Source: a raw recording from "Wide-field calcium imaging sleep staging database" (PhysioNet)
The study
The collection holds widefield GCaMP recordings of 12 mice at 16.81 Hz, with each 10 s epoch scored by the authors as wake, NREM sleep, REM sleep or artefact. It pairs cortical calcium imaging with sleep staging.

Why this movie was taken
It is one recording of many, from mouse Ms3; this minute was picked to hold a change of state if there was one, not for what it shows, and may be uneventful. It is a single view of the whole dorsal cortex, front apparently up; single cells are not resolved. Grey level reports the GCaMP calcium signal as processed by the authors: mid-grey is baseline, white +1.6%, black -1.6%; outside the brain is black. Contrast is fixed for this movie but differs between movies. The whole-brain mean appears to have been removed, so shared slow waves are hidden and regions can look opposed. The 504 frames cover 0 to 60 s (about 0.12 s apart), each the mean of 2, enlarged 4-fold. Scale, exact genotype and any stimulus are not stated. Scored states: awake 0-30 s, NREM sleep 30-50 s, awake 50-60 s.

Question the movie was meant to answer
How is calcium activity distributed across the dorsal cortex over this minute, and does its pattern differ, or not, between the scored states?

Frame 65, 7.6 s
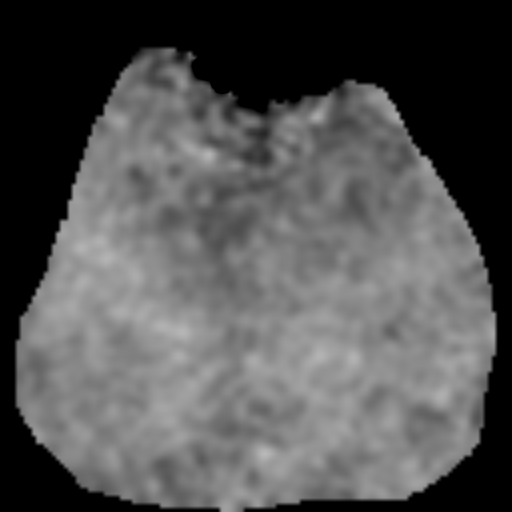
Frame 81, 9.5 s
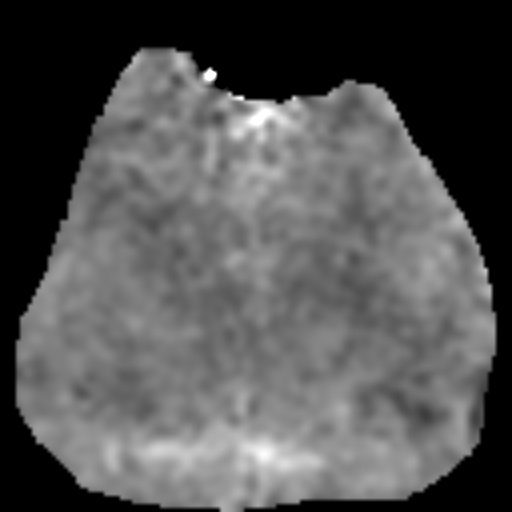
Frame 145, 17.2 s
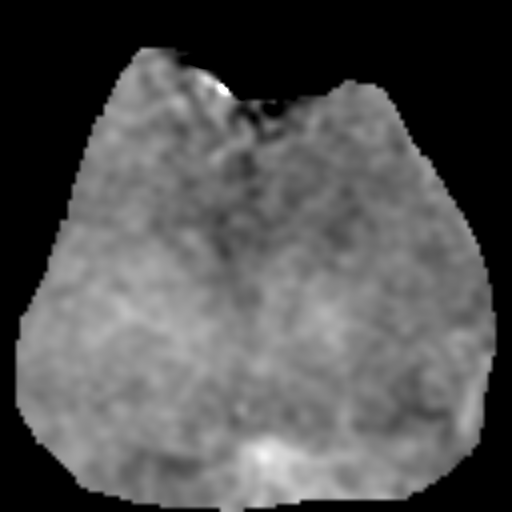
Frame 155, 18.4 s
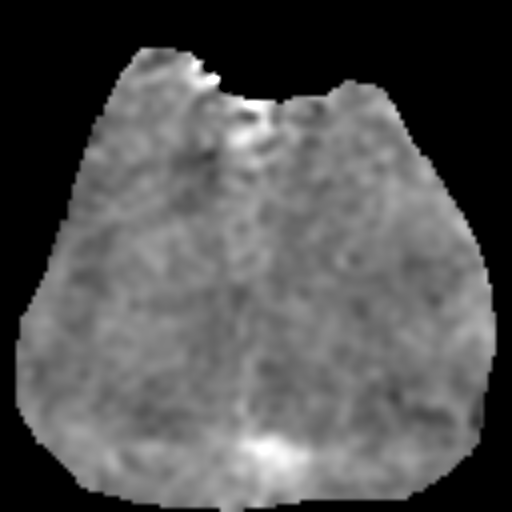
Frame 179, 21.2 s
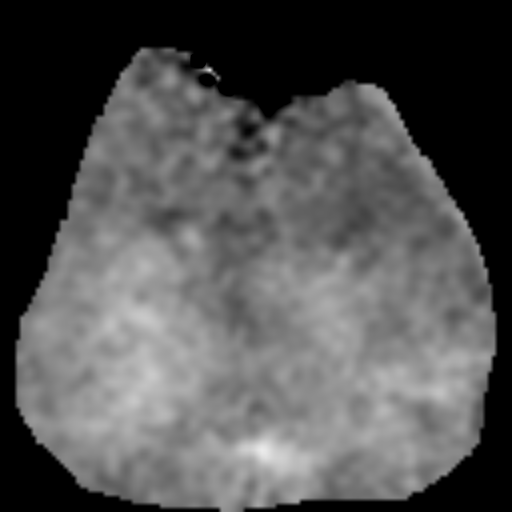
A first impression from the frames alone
The rear band brightens when neighbouring cortex is low and fades when it is high, so it may be an inverted readout of the hidden global signal. Seen: the lateral parts of the band are prominent when posterior cortex is low or flat (9.5, 18.7, 25.8, 29.0, 39.2, 47.8, 54.2 s) and weak or dark when it is raised (7.6, 17.1, 21.2, 35.1, 49.6 s). Its front border is sharp, as if the tissue changes there. Established principle: after subtracting a brain-wide mean, a site with little signal of its own shows the mean inverted. Inference: if this band is sinus or non-cortical tissue, its fading would mean that total cortical calcium is high during the contrasts. The contrasts would then be brain-wide events weighted to posterior cortex, not frontal and posterior areas trading activity. The medial core stays bright and must have another contribution.

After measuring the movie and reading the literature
Rear band is no proven global-signal readout
A bright strip at the back of one mouse's brain images is real, but it only weakly opposes the cortex in front of it in this minute and does so in few other recordings, so it cannot be trusted as an upside-down copy of the removed brain-wide signal.

The deciding test, comparing the band with the brain-wide mean before its removal, cannot be run: that mean, raw fluorescence, reflectance and motion are absent from the record. What follows limits the claim rather than proving a cause.

Behind the posterior cortex of mouse Ms3 lies a bright transverse strip. The reader saw it brighten when neighbouring cortex was low. The strip is real; the see-saw is weak. In the 12 picked frames r is -0.48; over all 504 it is -0.24 for both sides averaged, and -0.11 without one event. Slow right-sided fluctuations do oppose the cortex (-0.29, p 0.01), but fast ones go the other way (+0.30). Of eight posterior peaks, three have a high band. A clear raw negative correlation recurs in 1 of 5 other movies, on one side of fc12.

Opposition to the wider cortex cannot identify a source. With the mean removed, rear and rest must nearly cancel: the measured slope is -0.195, arithmetic requires -0.201. Mean removal could thus have produced this pattern, and frame selection exaggerated it. Two-frame averaging is unlikely to matter for swings lasting seconds.

If the strip were silent tissue showing an inverted mean, other silent sites should share its trace. Left band and right edge do not (0.03), nor do right band and frontal sinus (-0.23), but core and edge partly do (0.39). Simulation shows that subtraction inverts silent sites and regression does not. The same university's earlier GCaMP study regressed the mean (PMC5648115); the method used here is not stated.

The band also has local events. In fc6, 0 of 10 abrupt band jumps, and in fc8 0 of 17, coincide with a jump in the adjacent cortex; in fc12 16 of 49 do; fc7 has none. Sharp edge-bound patches accompany the largest. Motion is inferred, not measured.

Against my reading, the right band's slow map is similar in fc6, fc8 and fc7 (0.69-0.85; not fc12) and follows the main cortical pattern (0.48-0.53). Movement does not explain that. Zero-sum coupling, scattered light or an inverted mean could.

The best account, about 65%, is rear non-cortical tissue or sinus with local residuals, coupled to the cortex by mean removal. The reader's reading stays possible at about 10%. All this concerns one minute and four movies of one mouse. The band should not be used as a proxy for the hidden global signal, and it does not show that the frontal-posterior contrasts are brain-wide events. Negative correlations after global regression are well known (PMC5489207); nothing biological is left as new.

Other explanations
A. Inverted readout of hidden global calcium (reader's), about 10%. For: mid-cortex opposition, reproducible right-band map in 3 of 4 Ms3 movies, partial sharing with edge, slow right r=-0.29. Against: opposition is largely arithmetic; 2 of 3 other Ms3 movies have positive raw correlation with adjacent cortex; no common trace with frontal sinus; regression would remove it.

B. Genuine cerebellar/collicular calcium, about 12%. For: Thy1-GCaMP6 is expressed in cerebellum, if this line was used. Against: edge-bound abrupt patches. Not excluded.

C. Scattered cortical light reaching the band, about 12%. For: right band follows cortical PC1; fc7 left band +0.65 with adjacent cortex. Against: main adjacent-cortex r is negative.

D. Frame noise, about 1%: the band forms its own seed cluster in 4 of 4 Ms3 movies.

Separate from cause: selection and local contrast largely explain the apparent see-saw in this minute (picked -0.48, all -0.24, no event -0.11).

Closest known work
PMC5648115 (opened, selected passages), nearest: same university, Thy1-GCaMP6 widefield, awake and anaesthetised mice. Same: masked brain mean removed. Differs: says it was REGRESSED from each pixel; retrieved passages have no rear band and no sleep.

PMC5489207 (opened, selected passages): human fMRI consensus; regression makes the mean seed beta over the brain exactly zero, so negative values appear. Differs: fMRI, no inverted silent tissue.

PMC12272202 and PMC4923135 (openings only): large-vessel anticorrelation and spurious negatives after global regression in human BOLD; leads only.

Left as new: nothing biological; only the caution that this dataset's rear band is not a usable proxy.

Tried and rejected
Posterior-quartile contrast, low vs high: band 0.31 vs 0.27% left, 0.20 vs 0.14% right. Delta-band SD in NREM: left band 0.13, 0.11 vs 0.07-0.20 in wake; no NREM rise, but cortex shows none either, so uninformative. Random ROI pairs: r=-0.12 lies within the null (5-95% -0.45 to 0.79). PCA: PC1 (29%) barely loads on the band in amplitude, yet the slow right band correlates 0.48 with cortical PC1. Hidden-signal bound of 0.04% from left band-edge covariance dropped as a firm limit: other pairs give 0.10-0.22% and silence is assumed. Simulated 0.6% subtraction gave 0.78-0.90 for band/edge pairs but only 0.37-0.44 for sinus pairs, so the sinus test is weaker. A check failed on import; a check output was cut, fc12 recomputed in a check.

